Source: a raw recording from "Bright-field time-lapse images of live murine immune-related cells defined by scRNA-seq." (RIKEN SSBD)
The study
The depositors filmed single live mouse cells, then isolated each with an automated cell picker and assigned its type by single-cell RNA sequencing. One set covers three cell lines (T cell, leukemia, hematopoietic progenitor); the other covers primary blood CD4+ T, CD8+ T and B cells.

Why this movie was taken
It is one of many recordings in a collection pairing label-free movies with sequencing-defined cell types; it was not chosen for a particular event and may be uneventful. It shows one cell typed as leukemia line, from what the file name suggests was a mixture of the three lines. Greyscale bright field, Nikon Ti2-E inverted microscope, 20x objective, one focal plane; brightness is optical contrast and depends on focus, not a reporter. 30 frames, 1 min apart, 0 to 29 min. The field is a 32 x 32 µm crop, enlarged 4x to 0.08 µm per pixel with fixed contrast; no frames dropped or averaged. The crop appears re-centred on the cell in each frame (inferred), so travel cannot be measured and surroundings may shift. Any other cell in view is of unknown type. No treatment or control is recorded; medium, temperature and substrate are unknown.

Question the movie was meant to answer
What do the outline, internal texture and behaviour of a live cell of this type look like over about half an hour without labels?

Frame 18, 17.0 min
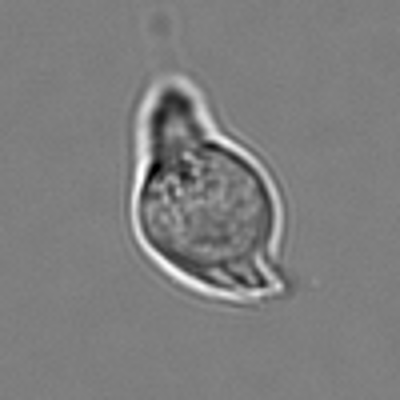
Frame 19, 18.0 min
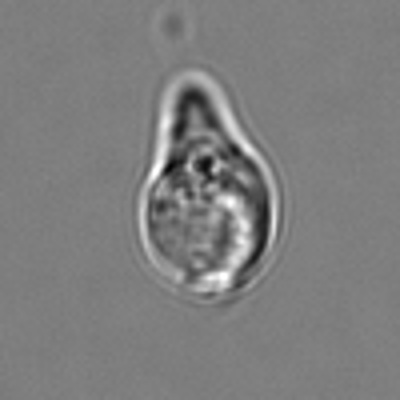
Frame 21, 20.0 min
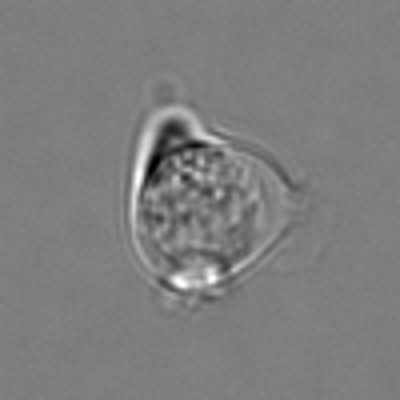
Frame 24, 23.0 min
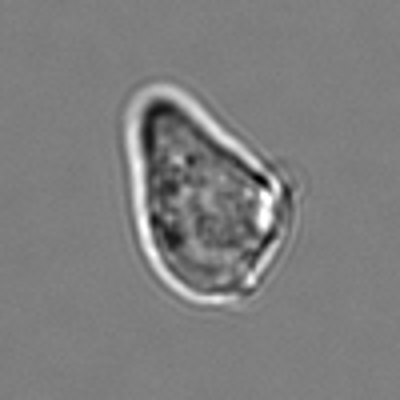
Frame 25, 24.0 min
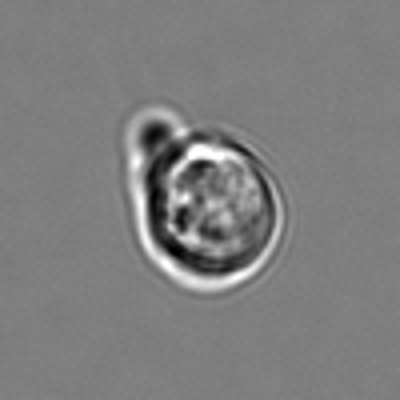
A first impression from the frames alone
A trailing spot follows the tail during a run but stays behind when the tail backs toward it, like a bead on a flexible tether. Frames: the spot appears about 4 µm behind the tail at 17 min. It moves forward with the cell at 18 min. It barely moves when the cell backs up, so the gap closes to about 1.5 µm by 20 min. At 27-29 min a spot sits about 3 µm behind the tail while the cell runs about 21 µm, with a fainter streak continuing beyond it. Inference: this one-way coupling fits a bead on a membrane tether that is taut in runs and slack in reversals. It argues against fixed debris and against an optical ghost, which would keep a constant offset. The streak beyond the spot suggests a longer fibre. Established: migrating cells leave retraction fibres that can carry swellings. Nothing here identifies a migrasome, and the spots before and after the 21-25 min gap may differ.

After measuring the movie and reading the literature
A crawling leukemia cell appears leashed to one spot
In one movie, a crawling mouse leukemia cell drags a thin straight thread from its tail that in 14 of 16 frames points back to the same place on the dish, while its tail moves between about 9 and 30 micrometres from that place, and a small bead on the thread travels a few micrometres behind the tail.

What cannot be tested comes first: there is no membrane dye, z-stack, fibre cutting or full field, so what the thread is made of, whether it is under tension, and what the bead is remain open. Everything below is one cell in one movie.

That cell drags a thin thread from its tail with a small dark bead on it. The bead is 12-21 grey levels deep against a background SD near 1 in 7 frames, and the thread beats side controls in 13 of 16 frames.

The movie is re-centred on the cell, but the faint background lets each frame be placed in dish coordinates; a separate particle that stays within about ±0.8 µm while the cell moves about 28 µm confirms this and argues against flow. Re-centring and fixed-contrast enlargement cannot make a bead whose gap to the tail changes, and nothing was averaged. My background subtraction does matter for the faint parts.

After subtraction, the thread points within 0.64 µm of one dish point in 14 of 16 frames, far better than shuffled angles or the cell's own axis. Without it the count is 11 of 16, and the frames in which the cell turns (22-28) no longer pass alone. In the one frame where it can be measured, the thread ends near that point. I read this as a tether left on one adhesion, about 80% likely. Tail-to-anchor distance runs 14.5, 20, 9 and about 30 µm; the last is extrapolated beyond the crop.

The first reader was right that a bead rides with the tail on a thread and that debris and optical ghosts fail. The one-way coupling rests on a single interval, in which the tail backs 2.7 µm and the bead 0.7 µm; in the minute before, the gap closes because the bead moves forward. No slack is visible. At 27-29 min the bead keeps about 3 µm from the tail while, if the anchor holds, the part beyond grows from 7 to 26 µm, so the thread is not stretching evenly.

A trailing fibre appears in 1 of 5 other movies, the only other persistently polarised cell; a carried bead or a fixed anchor in none.

Anchored, load-bearing tethers up to 30 µm, sometimes with swellings, are known in neutrophils rolling under flow (PMC4928115), and swellings on retraction fibres from migrasome work (PMC9950420). What is left as new is the setting: a self-propelled leukemia cell without visible flow, one apparent anchor for about 15 min, and re-lengthening. No paper for the dataset was found.

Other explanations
1. Fixed debris: excluded, the spot moves about 19 µm in the dish in 2 min while a real particle stays put; <2%.
2. Optical ghost or fixed-offset artefact: excluded, gap varies 1.2-4.4 µm; <2%.
3. Free filament trailing in fluid: about 8%. It should follow travel or cell axis. In frames 22-23 the fibre is at about -10°, the cell axis at about -38°, and the cell is moving toward the fibre. But frames 29-30 fit trailing equally well, and the anchor test is weaker in unsubtracted data.
4. Retraction fibre lying along the dish from an earlier path: a variant of the favoured view; it would also stay put, but would not need tension.
5. Foreign elastic strand (matrix, DNA) with stuck debris: not excluded, about 15%.
6. Spot is a defocused kink rather than a swelling: not excluded with one focal plane, about 20%.
7. Two different beads before and after 21-26 min: not resolved.
8. Migrasome: cannot be tested; the bead travels with the cell in runs, unlike stationary deposits.

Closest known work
Nearest, PMC4928115 (opened): rolling mouse neutrophils trail tethers 1.2-30.1 µm long (mean 9.8) with substrate anchor points, load-bearing, sometimes with grape-like structures. Same: anchored, length range, swellings. Left as new: self-moving leukemia cell without visible flow, one apparent anchor for about 15 min, shortening and re-lengthening, bead staying near the tail.
PMC8230032 (opened): review of neutrophil tethers; about 200 nm thin, about 20 µm long, retract given time; flow-free cytonemes form in minutes. Mechanics as here.
PMC9950420 (opened): swellings form on retraction fibres, mature into migrasomes; uses markers, which are absent here.
PMC12887596 (opened): amoeboid Dictyostelium leave fibres with vesicles that stay put; here the bead goes with the cell.
PMC7806483 (opened): neutrophil tails elongate by adhesion and detach; no detachment seen here.
PMC9763939 (opened passages): B-leukemia amoeboid migration with uropods; no anchored tether in those passages.
PMC6334941 (abstract only): theory of solid particles moving in membrane tethers.

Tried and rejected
Registration limited to ±38 px gave a false match for frames 12-13 (r 0.34); a wider search gave r 0.73. The first fibre tracer locked on cell halos in frames 13, 23 and 27; masking the cell and limiting angles to ±75° moved frames 23 and 27 onto the fibre. That change was made after seeing the first result. Anchor test repeated on unsubtracted data: weaker. Side-control search: fails in 3 of 16 frames. Anchor test on plate6_65 did not beat its shuffled null (2.15 px against null minimum 0.99, frames 11-19; 0.74 against 0.70, frames 22-30). Contrast along the tail-anchor line is only -0.19 in frame 23, and along the first hand-drawn axis in frame 26 it was -0.03, within controls. The progenitor and T-line movies were viewed but not registered.

